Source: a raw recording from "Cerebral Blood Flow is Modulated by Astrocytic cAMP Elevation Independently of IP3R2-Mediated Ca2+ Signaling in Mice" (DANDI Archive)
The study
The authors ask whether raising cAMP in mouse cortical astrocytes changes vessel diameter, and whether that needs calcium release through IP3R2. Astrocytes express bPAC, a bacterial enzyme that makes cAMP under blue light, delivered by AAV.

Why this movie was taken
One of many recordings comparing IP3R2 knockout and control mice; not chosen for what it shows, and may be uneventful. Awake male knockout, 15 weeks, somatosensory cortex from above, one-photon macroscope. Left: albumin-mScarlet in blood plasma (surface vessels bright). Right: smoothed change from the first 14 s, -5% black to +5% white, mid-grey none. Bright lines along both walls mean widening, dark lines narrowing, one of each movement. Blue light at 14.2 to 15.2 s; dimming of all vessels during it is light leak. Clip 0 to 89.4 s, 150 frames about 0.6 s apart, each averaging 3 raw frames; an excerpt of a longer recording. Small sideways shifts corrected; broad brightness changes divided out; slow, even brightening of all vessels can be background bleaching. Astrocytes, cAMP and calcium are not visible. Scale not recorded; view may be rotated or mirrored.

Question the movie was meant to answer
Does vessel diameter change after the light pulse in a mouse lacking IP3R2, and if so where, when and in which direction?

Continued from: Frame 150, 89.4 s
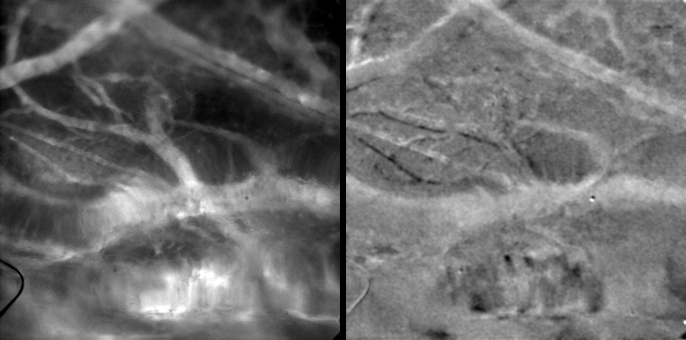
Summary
Pial arterioles set their calibre through smooth muscle tone, while veins follow pressure more passively. Albumin-mScarlet marks plasma in the lumen; the astrocytes, which would signal through bPAC-made cAMP, are unseen.

The main events began before any light. The large upper-left vessel widened by about 18% at 9.0 s and was back at rest by 12.0 s. From about 10 s, a slim companion of the large opposite vessel and a slender vessel beside the tributary narrowed by a fifth to a quarter, and the tributary stem widened by about 5%.

After the pulse (14.2 to 15.2 s), the upper-left vessel widened once more, by about 12% at 16.2 s, then stayed within about 3% of its resting calibre until brief, small widenings at 73.8 and 89.4 s. Its dark walls against the 14 s average are not a narrowing, because that average includes the early widening. The narrowed vessels reopened over 10 to 15 s, and the tributary returned to rest by about 60 s. Plasma-rich streams crossed the trunk at 12.0, 49.8, 54.0, 69.0, 73 and 89.4 s, brightening it without lasting widening.

Body movement or arousal probably set off much of this; behaviour was not shown.

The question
Partly. No consistent, sustained diameter change follows the light in this knockout through 74 s. The second widening of the upper-left vessel starts during the pulse, at 15.0 s, but lasts about two seconds and repeats a larger one that needed no light (7.8 to 10.8 s). The tributary's paired bright walls at 30.0 s belong to a widening that began at about 8 s. The one lasting candidate is a slender vessel beside the tributary, about a tenth wider along part of its length at 30.0, 41.4, 61.8 and 79.8 s than in the first seven seconds. It follows a narrowing that preceded the light, is lost during each later event, and is about half a pixel, so it is weak evidence. A small or late response could be hidden by motion, focus and a short, disturbed baseline. Without controls, the movie cannot show whether IP3R2 is needed.

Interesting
1. Bright plasma travels through probable veins. It starts at the trunk's far left end and moves along one margin (11.4 to 12.6, 49.2 to 50.4, 53.4 to 54.6 s), and a column crosses the faint curved vessel toward the trunk (87.6 to 88.2 s) without widening it. Red cells are dark against labelled plasma, and a branch can receive plasma with almost no cells (PMC9191662). I am fairly sure this is flow of cell-poor blood, unsure of its trigger. Labelled red cells with faster imaging would test it.

2. The slim companion and the slender vessel narrow together, strongly from about 10 to 20 s and again near 49, 54, 68, 85 and 88 s, often just before or with a venous stream. Locomotion mostly dilates arteries in this cortex (PMC7556878) but constricts most dural vessels (PMC4181491), so the vessel type matters. Confidence is moderate for narrowing, low for mechanism. Labelled smooth muscle, depth-resolved imaging and recorded locomotion would help.

3. The upper-left vessel widens quickly, within about a second, once before and once during the light. A pressure surge in a thin-walled vein is my guess, with low confidence. Light-free recordings with breathing and movement tracked would show how often this happens.

